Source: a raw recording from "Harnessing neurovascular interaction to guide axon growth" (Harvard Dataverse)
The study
The authors grow microvessels from human brain endothelial cells (hCMEC/D3, unlabelled) and GFP-labelled human brain pericytes in a collagen/hyaluronan gel inside a microfluidic device, and test their barrier function. No neurons are described in this assay.

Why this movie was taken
It is one of many stage positions recorded for the barrier assay, with or without thrombin. This device was, by its file name, cultured without flow (static) and perfused at 1 µL/min; no thrombin is named. Per the paper, gels were at day 5 and 4-kDa FITC-dextran was perfused through the gel, outside the vessels. Grey is 488 nm fluorescence: GFP and dextran share this channel, so they cannot be separated by colour. Single confocal plane, 61 frames, 59.9 s apart, 0 to 59.9 min; 0.82 µm/pixel. Time 0 is the first frame; perfusion onset is unrecorded. Fixed contrast, gamma 0.7, smoothed; not registered, so drift can move cells or take them out of the plane. An abrupt view change at frame 57 is an inferred sample or focus shift. A field need not contain a lumen.

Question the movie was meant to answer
How does fluorescence change over time in the gel and inside any vessel lumens in view?

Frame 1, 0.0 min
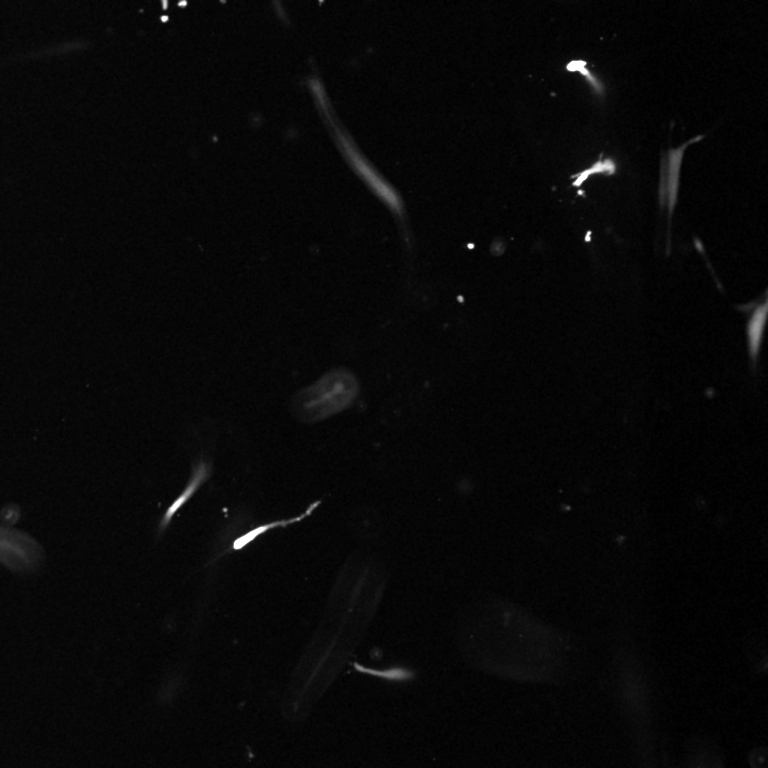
This gel holds two human brain cell types that together build capillary-like tubes. Endothelial cells form the wall and seal it with junctions, while pericytes settle on the outer surface and, in brain vessels generally, help stabilise those junctions through contact and secreted signals. The static culture matters because flow is known to guide vessel organisation and junction maturation in other systems.

The test runs inward: small 4-kDa dextran should move through the porous collagen/hyaluronan, and a sealed, dextran-free lumen would stay darker than the gel around it. Leaky junctions, or a tube open to the gel, would let it fill.

At this moment the gel is nearly black, so little detectable dextran has reached this field. The bright, elongated cells with tapering processes are most likely GFP pericytes, spread through the matrix in varied orientations; their extended shapes suggest they are attached to it. Differences in brightness probably combine GFP level with depth, and the broad, hazy outlines are probably cells out of the plane. Compact bright specks may be cell fragments.

The endothelium is unlabelled, so I cannot tell whether these pericytes line vessels. The large faint oval in the close-up is brighter than its surroundings, and could be an out-of-focus cell; no lumen can be identified yet.

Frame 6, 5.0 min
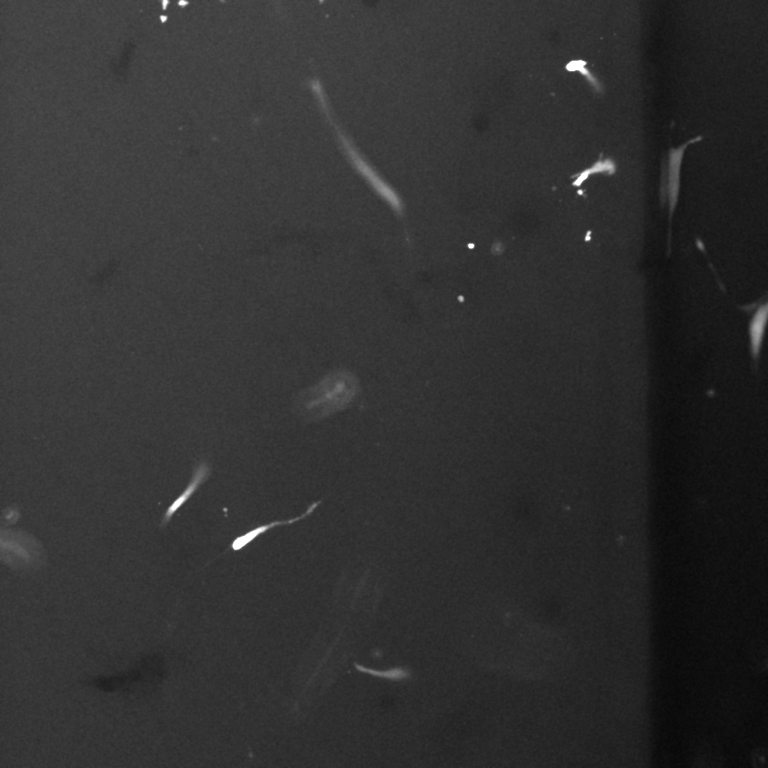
Dextran is now entering the gel. The matrix brightens faintly by about 2 min, clearly by 3, then faster, and it is brightest on the side away from the straight boundary. Its rise across roughly 600 µm in a few minutes is probably too fast for diffusion alone from one side, so perfusion may be carrying it through the pores.

Tracer rises much less beyond the boundary, although elongated cells lie there too. Such a straight edge is probably a device or gel interface rather than endothelium.

Irregular shadows emerge as the gel fills, the largest an elongated patch below the bright pericytes. Something there excludes dextran: unlabelled endothelial cells, a cell cluster or a closed lumen would all look dark, so this is not yet barrier evidence.

The bright pericytes keep their shape and place. Dimmer cells fade into the brighter matrix, which need not mean GFP loss.

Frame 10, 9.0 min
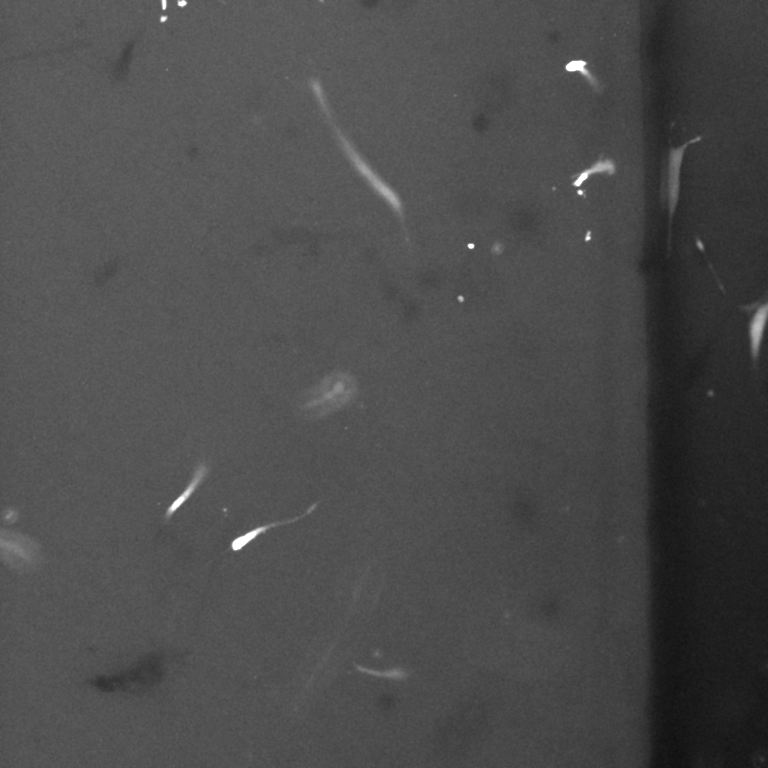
The gel is still loading with dextran, and tracer is catching up near the straight boundary. The matrix brightens through every minute of this interval and now looks more even, as expected when a small molecule spreads through open pores while perfusion keeps supplying it.

The filling gel reveals more shadows, all fixed in place. Many are rounded and about 15 to 30 µm across, the size of single cells, whose intact membranes exclude dextran. They need not all be endothelial: in the upper gel, a thin streak that was faintly GFP-bright at the start is now a faint shadow along the same line. Its low GFP has been overtaken by tracer, so dim pericytes can turn into shadows too. The largest shadow, roughly 75 µm long, could be a cell cluster or a short closed vessel segment. It brightens in proportion to the gel, as haze from gel above and below would make it do, so it does not demonstrate a leak.

Beyond the boundary, signal rises weakly and stays lowest right beside the edge. Tracer simply diffusing across would be highest there, which supports a device wall or separate compartment.

The bright pericytes hold their shape, with no visible response to the tracer.

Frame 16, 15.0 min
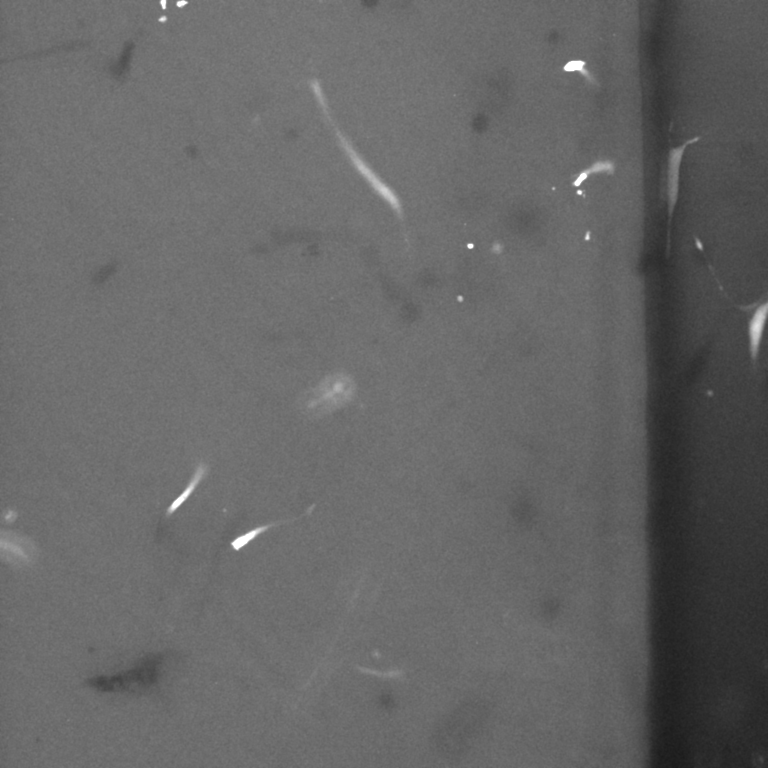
The gel is still loading with dextran, but ever more slowly. Uptake was steepest around 4 to 5 min and is now about a quarter of that rate, as expected when the gradient driving tracer into the gel shrinks. The matrix is more even, though still about a sixth dimmer toward the boundary, so filling is not finished.

The region beyond the boundary is filling too. It stays darkest beside the edge, so tracer is probably arriving by another route or being shaded by device structure. Pericytes lie even in that dark strip, and a cell-like shadow appears nearby, so this is more likely cell-bearing gel than solid wall.

Fuller gel reveals a broken chain of shadows, roughly 150 to 200 µm long, below the long pericyte. It could be unlabelled endothelial cells lining up as a cord or a vessel lying partly out of plane, but I see no lumen. The largest shadow remains darker than the gel.

One pericyte's thin process and a short cell in the lower gel lose contrast. Their own signal does not fall over these minutes; the tracer around them rises toward it, so this is mainly dim GFP being masked rather than retraction. Beyond the boundary another thin process becomes clearer, probably through slight focus drift.

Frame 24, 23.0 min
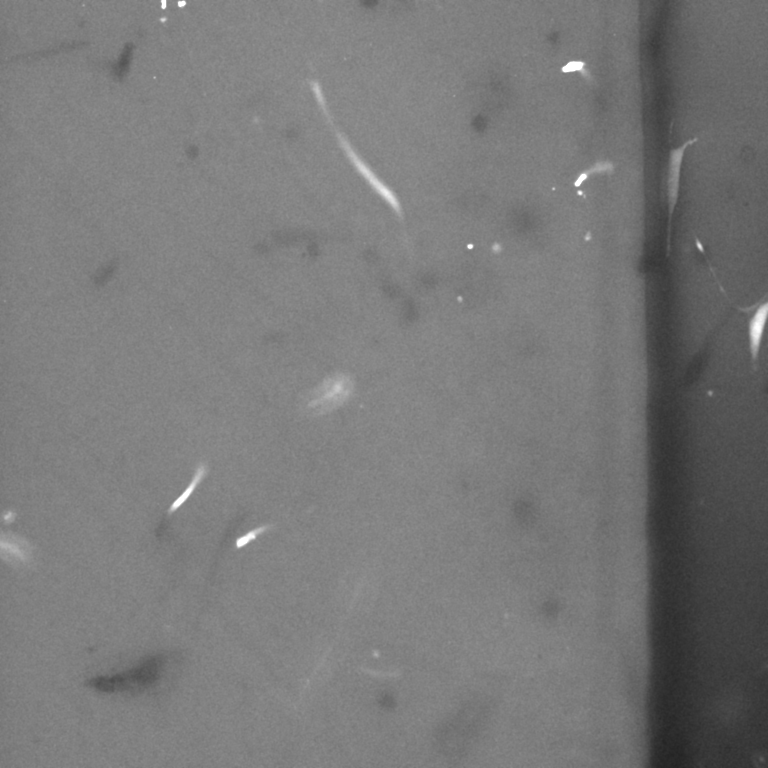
The gel is still taking up dextran, but more slowly than in the first minutes. It gains about a quarter over these eight minutes and shows no plateau yet. The region beyond the boundary gains about half again, catching up in proportion, and remains dimmest beside the edge.

That filling gives the shadow there a clear form: a spindle-shaped body with a thin tapering extension toward the bright pericyte's process. It is probably an unlabelled endothelial cell, or a GFP-poor one, whose membrane excludes tracer. It strengthens the case for cell-bearing gel on that side, but a possible contact is not evidence of a vessel.

The broken chain and the largest shadow stay darker than the surrounding gel, so neither has equilibrated with it. Solid cells would do the same, and I still see no lumen.

One pericyte's long process, fading since the start, is almost lost by about 22 min. Its signal does not drop in this interval; the gel has risen to match it, so it is probably masked by tracer and not retracted. That pericyte's body behaves differently: it truly dims from about 20 min, which fits focus drift, since some other cells gain brightness beyond what tracer adds.

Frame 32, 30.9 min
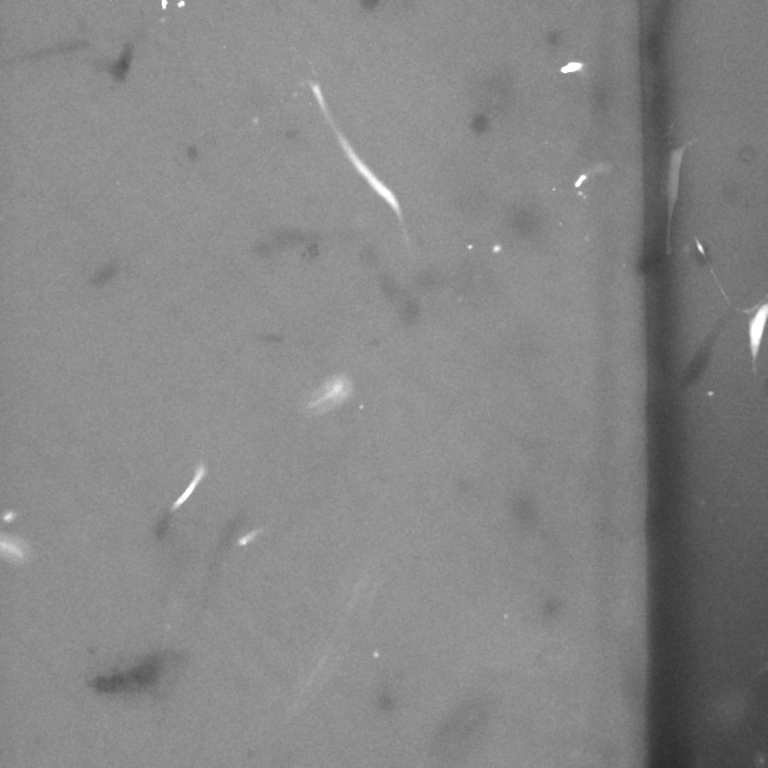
The gel is still taking up dextran, slowly but steadily: it brightens by roughly an eighth over these eight minutes. The region beyond the boundary gains about 40% and stays dimmest beside the edge, so the two sides are still drawing closer and delayed delivery must be part of their difference.

The largest shadow and the broken chain remain darker than the gel around them. Persistent exclusion this long fits intact cell membranes, and would also fit a sealed lumen, but neither shadow shows a wall around a hollow centre.

Beyond the boundary, a small dark body becomes clearer around the bright spot at the end of the pericyte's thin process. This is probably a cell that excludes tracer, with GFP in only part of the in-plane profile.

Two faint parallel edges, about 140 µm long, become clearer in the lower gel. A hazy GFP outline has lain there from the start, so this is probably a thin or out-of-plane pericyte; the space inside is no darker than the gel, so it does not show a sealed lumen.

The short cell nearby fades into the gel as tracer overtakes its GFP. The long pericyte's lower process reappears and its body brightens more than tracer can explain, so focus drift is also at work.

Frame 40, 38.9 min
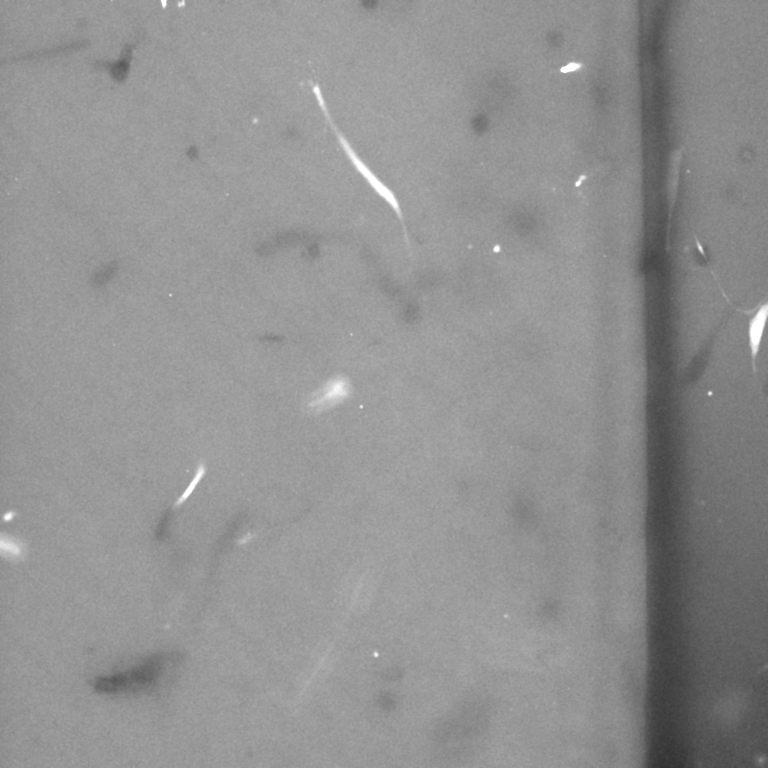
The gel is still gaining dextran, again by about an eighth over these eight minutes, so it has not yet levelled off. The region beyond the boundary gains about 30% but stays dimmer, especially beside the edge, so exchange with that side is slower or the edge is shaded.

The main change is in how cells look against the fuller gel. The short cell in the lower gel, GFP-bright at first, is now a shadow in nearly the same place, and the long process that had faded from another pericyte is now a thin dark line along its old course. These cells still exclude dextran and have not retracted; the tracer has simply outshone their modest GFP. So a shadow in this gel can be a dim pericyte, and the dark cells cannot all be read as endothelium.

The largest shadow and the broken chain stay dark, with no obvious filling. In the upper gel, a compact shadow shows short arms, which favours a spread cell over a rounded vessel section.

Beyond the boundary, the thin GFP process runs from the small dark-bodied cell to the bright pericyte. They may be in contact, though one plane cannot prove it. The long cell beside the boundary fades because its signal stops rising while tracer climbs, which masking plus focus drift could produce.

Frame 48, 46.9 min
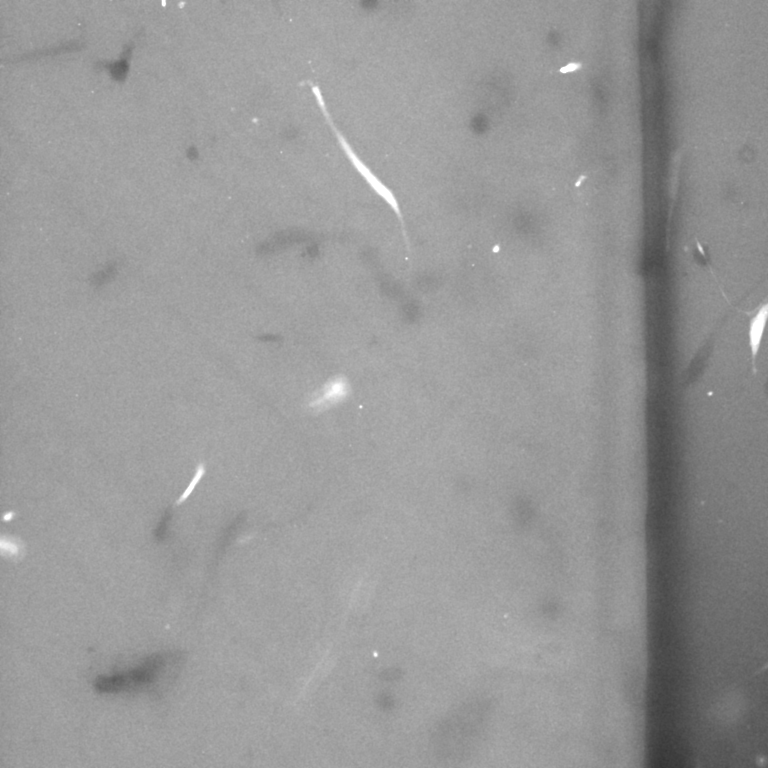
The gel now reaches its dextran plateau: it gains about 6% more, then stops rising at about 46 min, so supply and gel concentration are probably close to balance. Beyond the boundary the signal climbs by about a tenth but stays lower, darkest beside the edge, so slower exchange or shading there persists.

The largest shadow and the broken chain keep their outline and contrast. Prolonged exclusion of such a small tracer still fits intact cells, but with no lumen in view it says nothing firm about endothelial junctions.

Beyond the boundary, the spindle-shaped shadow's thin extension runs on past the bright pericyte's process, as it has since about 30 min. These cells may simply cross at slightly different depths. The thin GFP process to the small dark-bodied cell has lost contrast near its bend while its own signal has not dropped, so rising tracer explains most of this; its apparent continuity is weak evidence of contact.

The short cell in the lower gel stands out further as a shadow, and the other pericyte's process persists as a dark line. Both still exclude dextran, so their membranes are probably intact.

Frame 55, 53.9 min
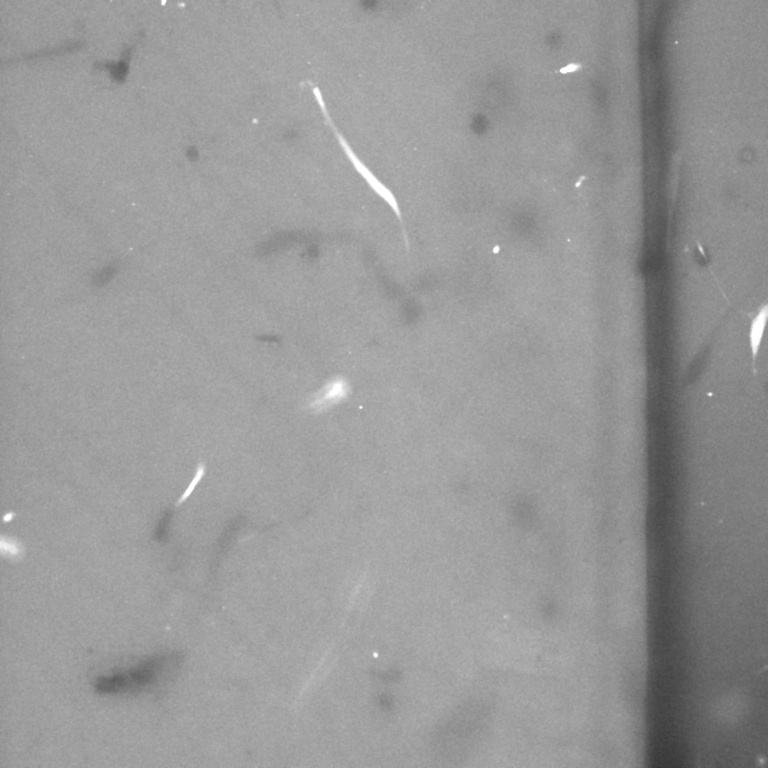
The gel is holding its dextran plateau: over these seven minutes the matrix signal stays flat, so supply and loss are probably in balance. Beyond the boundary, any further rise is slight and the strip beside the edge is still darkest. With so little change left, a lasting optical or structural cause, such as shading by the device, now looks more likely there than slow exchange alone.

The largest shadow stays dark and fixed, as expected of cells whose membranes still exclude tracer. The broken chain is unchanged too: a faint thin link between its arched upper part and the lower segment is no darker on average than before. It remains compatible with cells aligned as a cord, endothelial or GFP-poor, but no hollow centre shows, so endothelial barrier function remains untested here.

The bright pericytes keep their positions and brightness, and the short lower cell remains a tracer-excluding shadow. Over this interval the cells therefore show no response that the movie can resolve.

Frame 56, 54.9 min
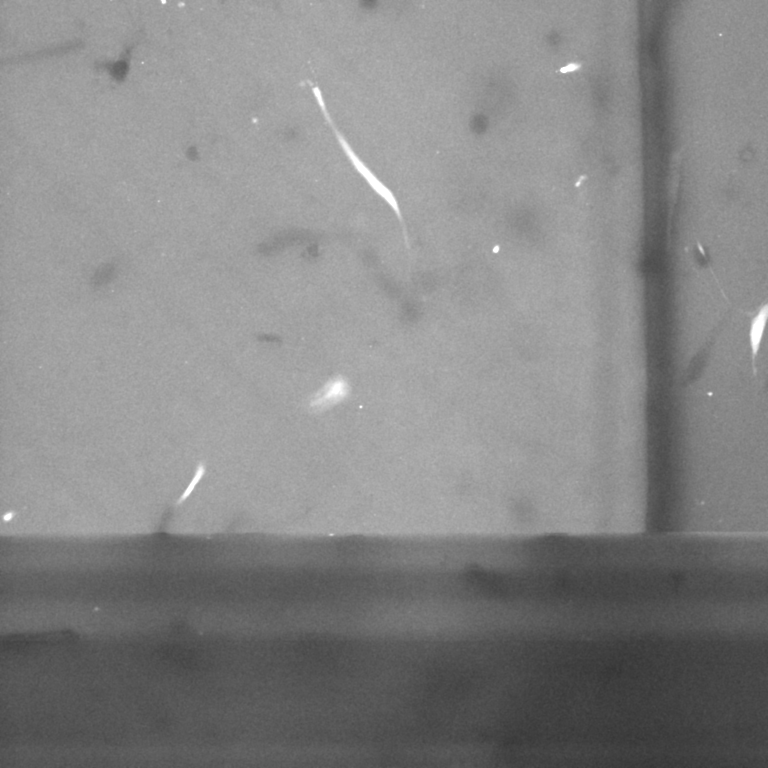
The gel still holds its dextran plateau, and the sudden darkening of the lower third is almost certainly not tracer loss. Along one straight line across the whole field, the gel, the device boundary, the largest shadow and the paired faint edges all vanish together, which no diffusion, leak or cell response could do within a minute. The sample or focus probably shifted while this image was being scanned, so the part below the line shows another position or depth.

Above the line, the dextran signal is flat, and the long pericyte, the broken chain and the other tracer-excluding cells keep their place and shape. New shadows below are probably other cells or device structure and cannot be matched to earlier ones, so nothing there measures uptake or barrier function.

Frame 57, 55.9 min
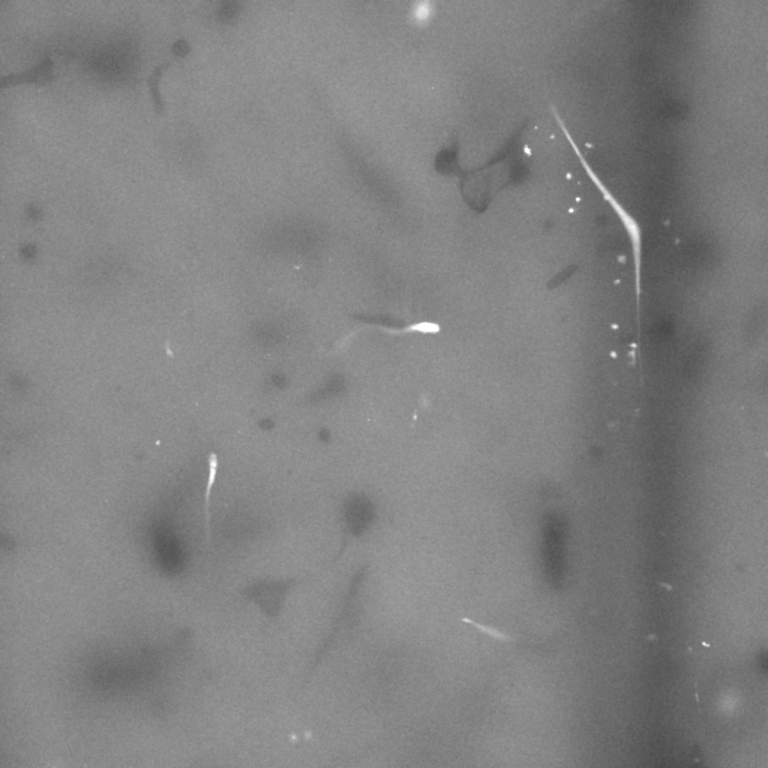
The gel now presents a different set of cells, so this minute shows no real uptake, loss or migration. Every earlier pericyte and shadow is replaced at once, which supports a sample or focus shift. The dark boundary keeps roughly its place but is broader and blurrier, so the view probably moved in depth, along that edge, or both. The dimmer gel cannot be read as dextran washout. The region beyond the boundary has not dimmed with it: it now reaches about nine tenths of the gel's signal, against about two thirds a few minutes ago. The remaining gap between the two sides therefore depended strongly on where the plane lay, as shading by the device would.

The new cells are informative as a snapshot. A long pericyte bends where it meets the boundary and runs along it, perhaps guided by the edge; specks around it may be cell fragments. Another pericyte's process runs beside a slender tracer-excluding cell, a possible cell–cell contact. Nearby, two dark bodies joined by thin arms look like cells linking up, endothelial or GFP-poor, an arrangement that could precede a vessel. The slightly dark patch their arms partly enclose might be thin cytoplasm or a small space, but I cannot call it a lumen.

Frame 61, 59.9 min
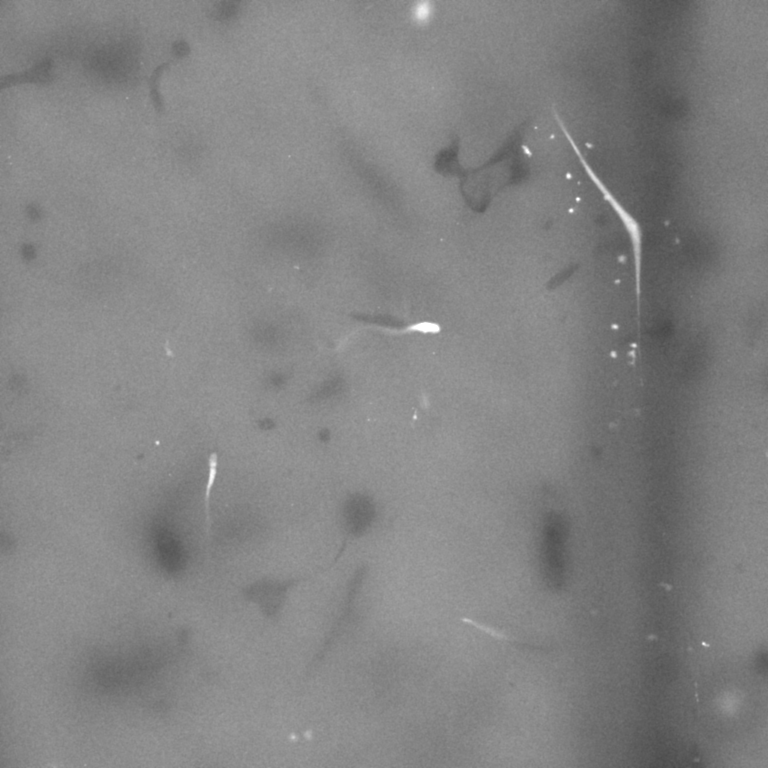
The gel's dextran signal stays flat at this second position or depth for the last four minutes, so supply and loss are probably balanced here too. The pericytes and tracer-excluding cells all hold their places, so nothing here reports migration or retraction.

The two linked dark bodies keep their thin arms, and the slightly dark patch between them neither fills nor clears. Thin cytoplasm above or below a small gap would look the same, so it is still not a testable lumen. Lower in the gel, a rounded dark cell's fine tail becomes clearer and points toward an arm of a triangular neighbour. They may be in contact, but such a small change fits focus drift better than growth.

Overall, the movie shows dextran loading the gel and reaching a plateau while cells exclude it. With no confirmed lumen at either position, it does not measure endothelial barrier function.

